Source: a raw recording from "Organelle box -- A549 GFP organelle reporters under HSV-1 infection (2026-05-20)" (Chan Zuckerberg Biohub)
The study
Live A549 human lung adenocarcinoma cells, each well carrying one GFP-tagged organelle marker, were left uninfected or infected with mCherry-tagged herpes simplex virus 1 at MOI 3 and imaged on a spinning-disk confocal every 3 hours.

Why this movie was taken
It is one of 16 infected fields (well C2) with the MAP4 marker; 9 uninfected fields (well D2) are the control. The collection records organelles during infection; nobody chose this field for what it shows, and fields of one well may overlap and are not independent replicates. Top left: GFP-MAP4, marking microtubules, as a maximum projection that may not span the cells' whole depth. Top right: label-free phase, one plane. Bottom left: the virus's mCherry, which fills infected cells, one plane. Bottom right: Hoechst (DNA), one plane. Eight frames, at 0, 3, 6, 9, 12, 15, 18 and 21 h after virus was added; 0.349 µm per pixel. Fluorescence is reduced in size and shown at fixed contrast with gamma 0.7; the brightest parts can saturate. Bleaching, drift and focus are uncorrected. Cells can move, divide or detach unseen between frames.

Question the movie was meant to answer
Do the microtubule marker, cell shape, nuclei and viral mCherry signal change over 21 h after virus is added, and if so when and in which cells?

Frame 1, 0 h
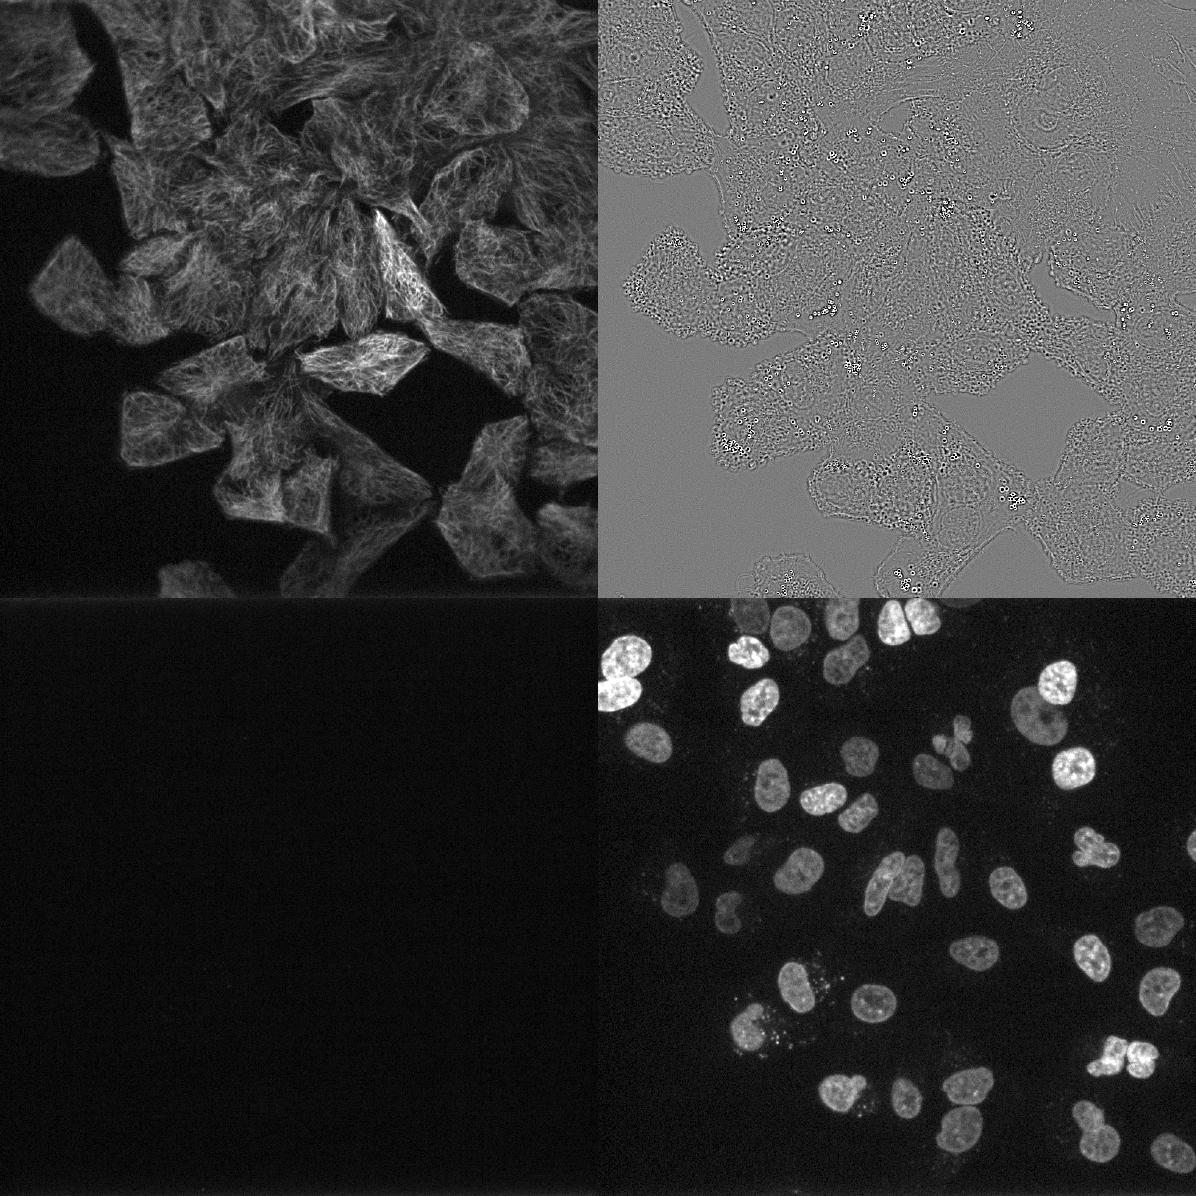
These A549 cells are flat lung epithelial cells, joined in islands with bare substrate between them. Each cell is braced by microtubules, which hold its shape, position organelles and serve as tracks for dynein and kinesin. GFP-MAP4 binds along those polymers, so it reports where microtubules lie, though its brightness also depends on how much marker each cell makes; two neighbours near the centre far outshine the rest. HSV-1 is known from other work to ride dynein toward the nucleus, release its DNA there, replicate in nuclear compartments and later disrupt the microtubule array and round the cell up. The experiment asks whether and when those changes follow viral gene expression, reported by mCherry.

At 0 h the cells show no sign of infection. mCherry is at background everywhere, as expected, since incoming particles bring little or no cell-filling reporter and it must be made anew. Fine filaments run through the spread cells to their angular edges, and phase shows thin, granular, attached cytoplasm. Most nuclei are smooth ovals with textured chromatin, but several are lobed or clustered, and one is very large. These irregularities, like the Hoechst-positive specks beside a few nuclei, precede any viral signal, so they should not later be credited to the virus.

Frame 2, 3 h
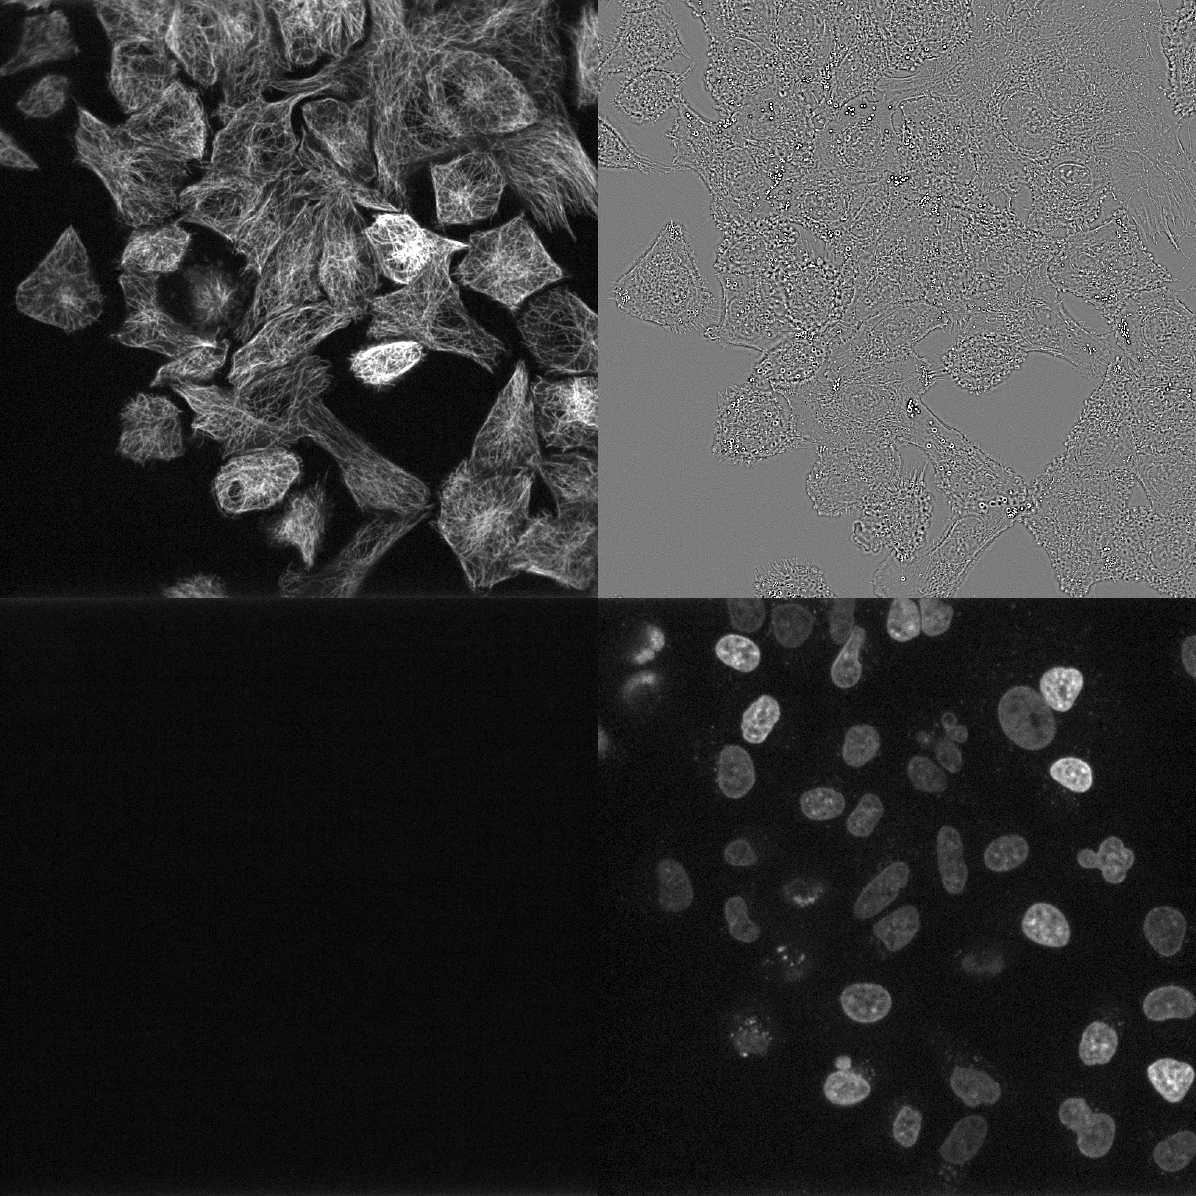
Many cells are pulling in their margins and becoming more compact, before any makes detectable mCherry. Gaps have opened within the island, both bright-marker cells have shortened, and one cell left of centre has drawn back from its neighbours into a blurred radial mound. Several of the most contracted cells now have faint or fuzzy nuclei, probably because the cells thickened and lifted their nuclei out of the single Hoechst plane, rather than losing DNA.

The microtubules remain polymerised: MAP4 outlines individual filaments, some radiating from a central focus, others curving along retracted edges. Retraction packs the filaments into a smaller area, which may help explain the brighter signal, though sharper focus could also contribute.

Actomyosin contraction with weakened adhesion is a likely cause. Uninfected cells imaged on the same schedule still lie spread in phase at 3 h, so imaging stress alone is unlikely to be enough. Viral entry or early genes could be the trigger, since a reporter takes time to accumulate and mature, but something in the inoculum or its handling is not excluded.

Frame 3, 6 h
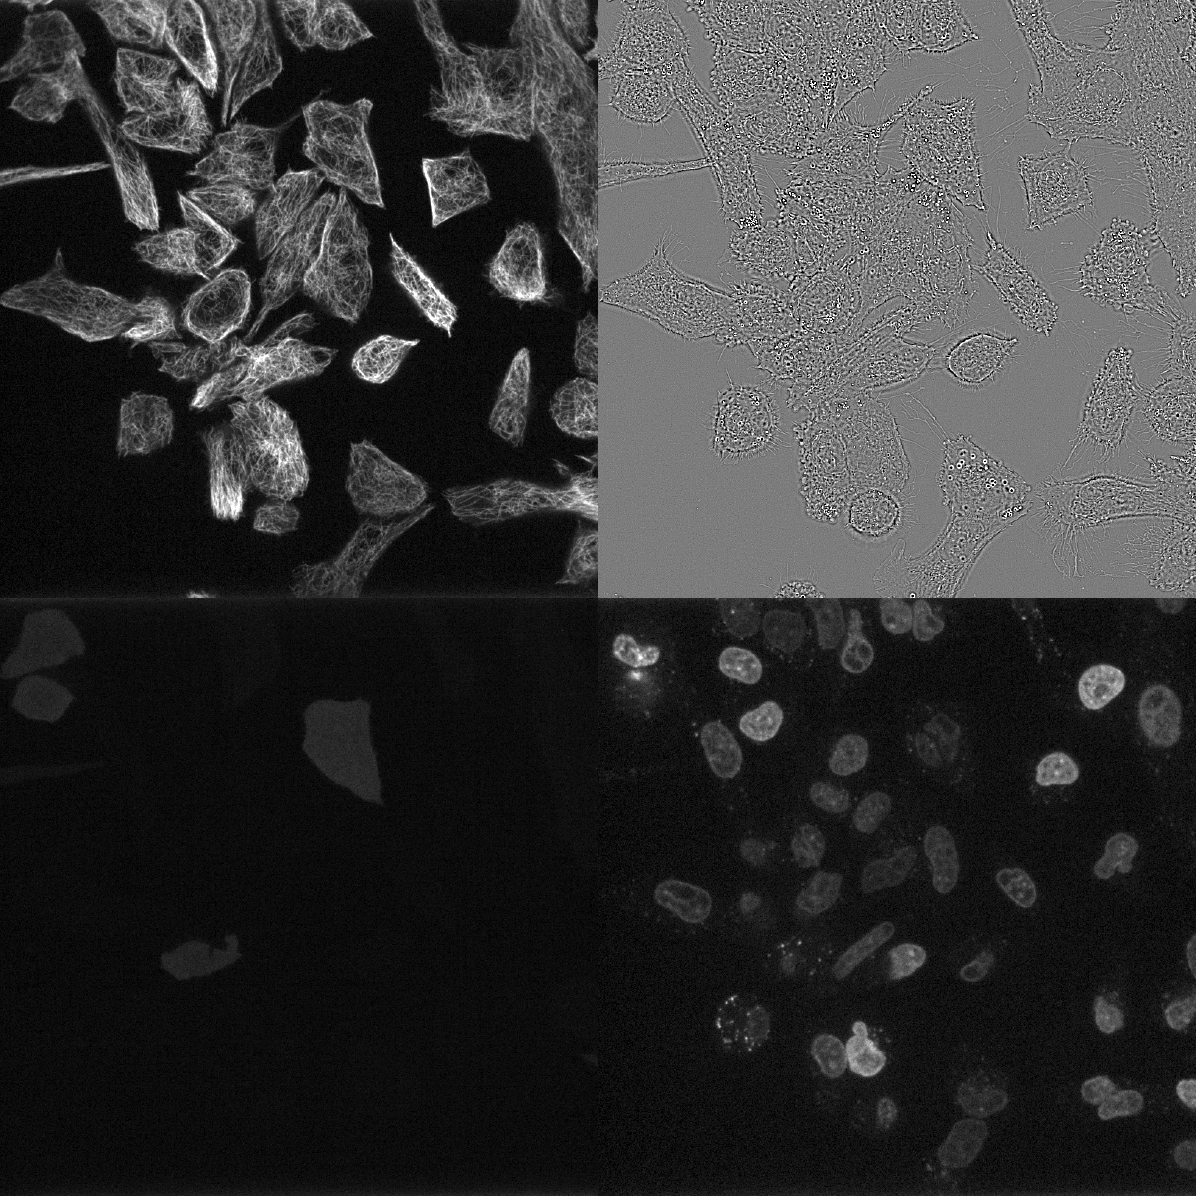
Viral gene expression has now become detectable: weak mCherry fills at least four cells, two at the upper-left corner, one angular cell above the island's centre and one at its lower left. The reporter takes hours to build up, so dark cells may be infected too.

Retraction has meanwhile spread across the island. Cells once in contact stand apart as narrow or compact bodies, many still tethered by thin retraction fibres. Contraction does not track mCherry: the angular positive cell remains fairly spread, while the spindle-shaped and teardrop cells beside the island have shrunk without detectable signal.

Microtubules are being rearranged rather than lost. Radial foci are less evident, and filaments now mesh through the cytoplasm or bundle along margins. HSV-1 is known to weaken centrosomal organisation, but contraction could also do this.

The former radial mound is probably now the oval cell with a microtubule rim; its clearer nucleus supports a focus effect earlier. Some nuclei show brighter rims, possibly early chromatin margination.

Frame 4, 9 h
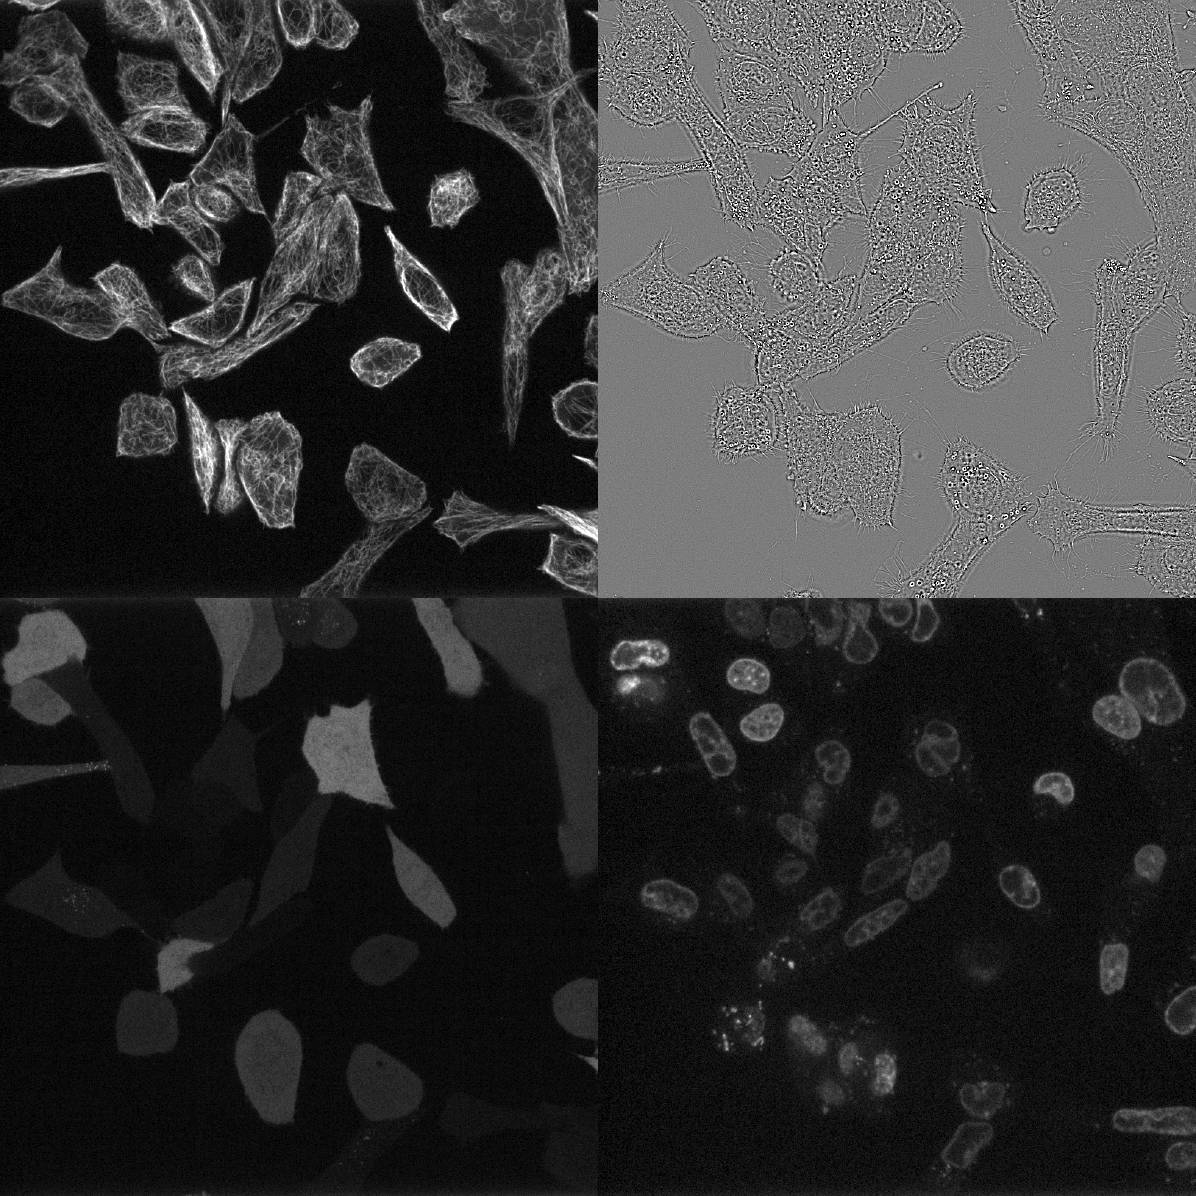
Viral gene expression has spread through most of the island. mCherry now fills well over a dozen cells, and the angular and upper-left cells that lit first are among the brightest, as expected if they began expressing earlier. The spindle-shaped and teardrop cells, contracted but dark at 6 h, are now positive, so some early retraction did precede the reporter in infected cells. However, the small square cell to their upper right has shrunk further without detectable mCherry, while the large upper-right cell is positive yet still spread; contraction and reporter remain loosely coupled.

Microtubules persist, but several compact cells, including the spindle and the former teardrop, now have bright marginal bundles around a sparser interior. Loss of centrosomal anchoring is a possible cause, as is packing by contraction.

More nuclei show Hoechst-bright rims around dim interiors, notably the spindle cell's and the large upper-right one. This strengthens the case for chromatin margination, probably by expanding viral replication compartments, though none is labelled here.

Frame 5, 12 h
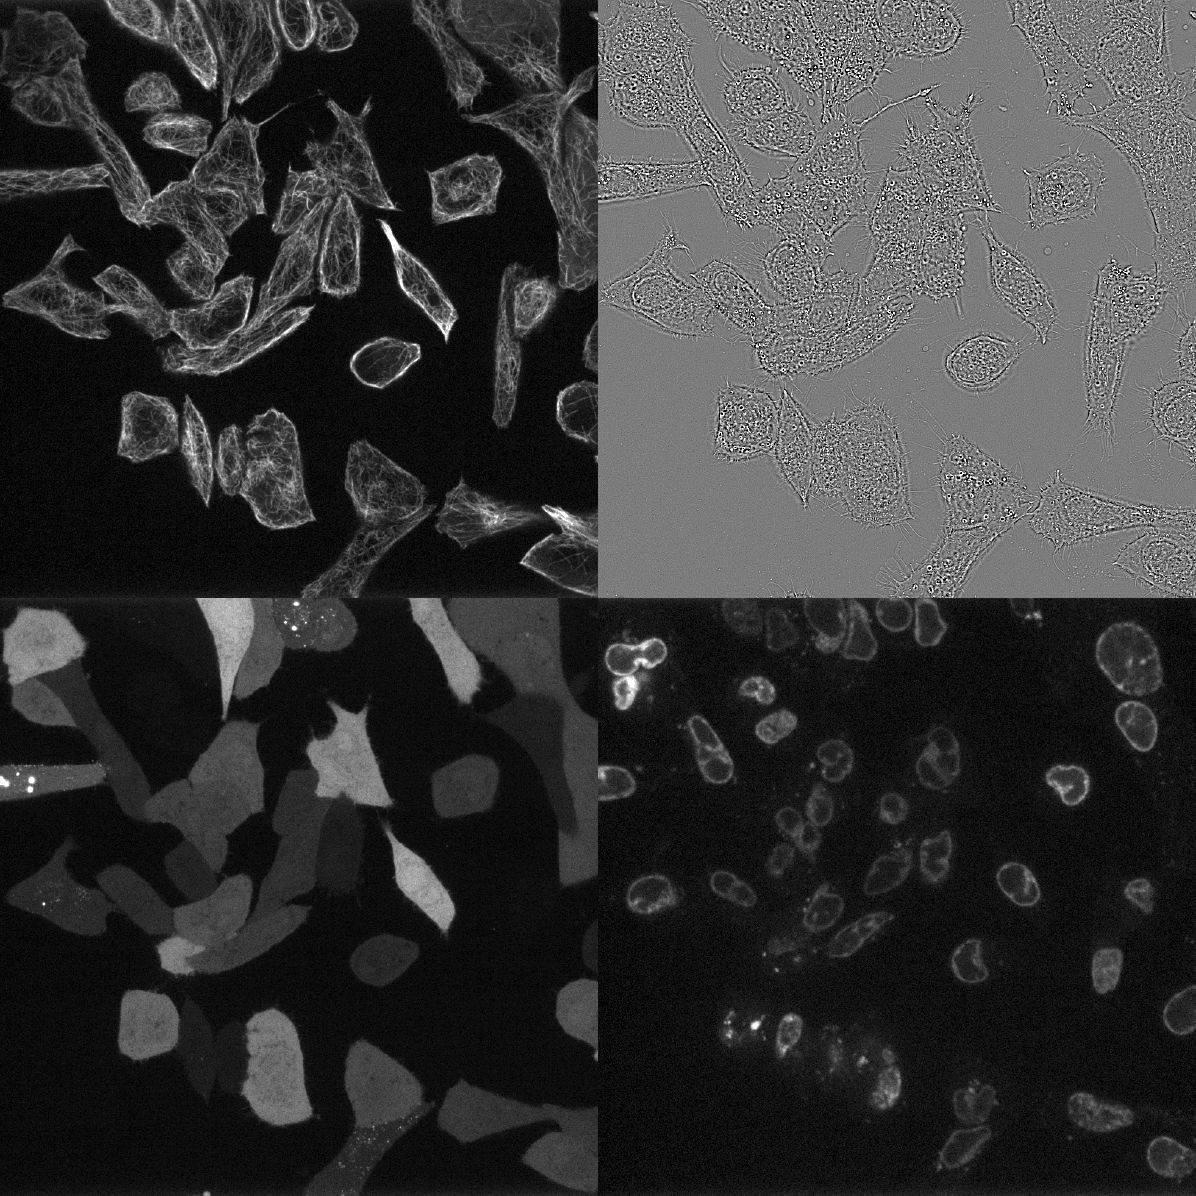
Viral gene expression has reached most of the island by 12 h, though not all of it. The triangular cell left of centre and the square lower-left cell have brightened strongly in mCherry, while the small square cell that shrank while dark at 9 h is now positive. That cell has also re-spread fully, from about 305 to 525 µm², slightly more than at 6 h, so its retraction was reversible rather than a step toward detachment. Two upper-left neighbours remain almost dark although one has just contracted sharply, and a tall, narrow cell with a rounded partner on the right is also near background; dark cells can therefore contract too.

The former teardrop, now oval, has its microtubules in a marginal ring with few interior filaments, yet its mCherry is under a fifth of the angular cell's, which keeps an internal mesh. Reporter level therefore does not predict reorganisation. Lost anchoring or selective depolymerisation could produce the ring.

Rimmed nuclei with dim interiors are now common, including the small square cell's indented nucleus, consistent with viral replication compartments pushing chromatin outward, as shown in other cells (PMC6832731). mCherry puncta, already faint in several cells at 9 h, are now large in the left-edge cell and one at the top; reporter may be accumulating in lysosomes, where mCherry resists degradation, but no marker tests this.

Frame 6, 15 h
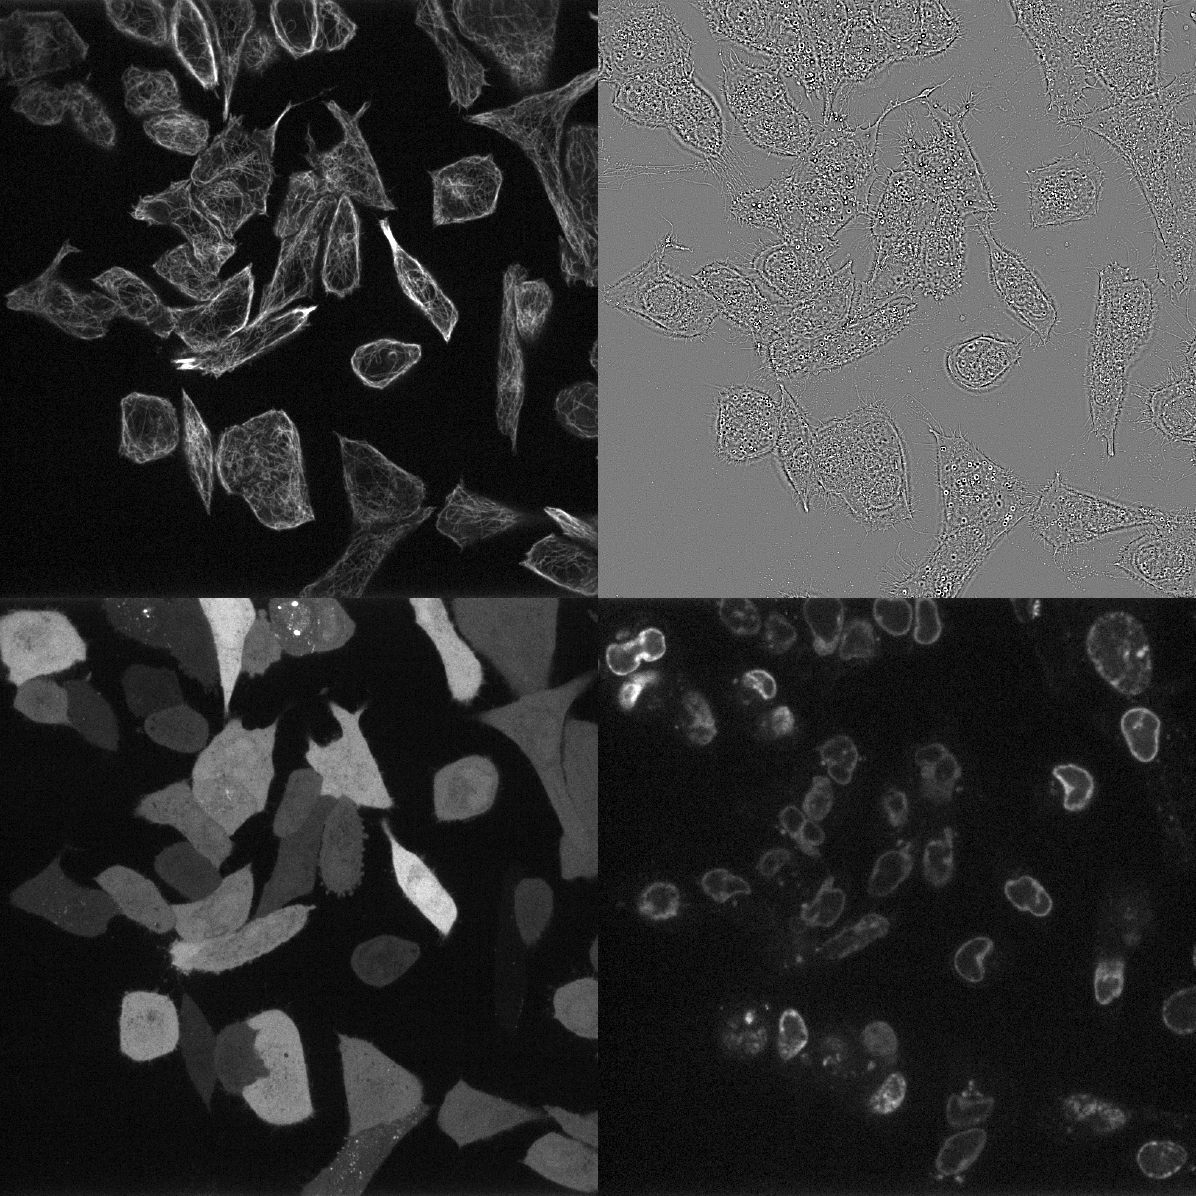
Infection is now catching up in the late cells: the two upper-left neighbours that were nearly dark at 12 h contain weak mCherry, as do the tall, narrow cell and its rounded partner on the right. This could reflect lower viral dose, slower expression or secondary spread; onset is known to vary by more than 3 h between cells even after a common inoculation (PMC5671993).

Shape changes remain cell-specific. The long cell bridging the upper-left group to the island has shortened into an oval, leaving retraction fibres, so its contacts released while some adhesions held. The punctate left-edge cell has left the field, by retraction or detachment. Meanwhile, the narrow cell beside the bright lower cell has re-spread, despite weak mCherry, and its ragged edge now pushes into the bright cell's footprint.

Microtubules persist even in strongly positive cells. The oval former teardrop has curved filaments inside its rim, so the ring was probably not a one-way loss, although filaments could also have come into the projected depth. Its nucleus and the small square cell's are deeply indented, with Hoechst-bright rims persisting.

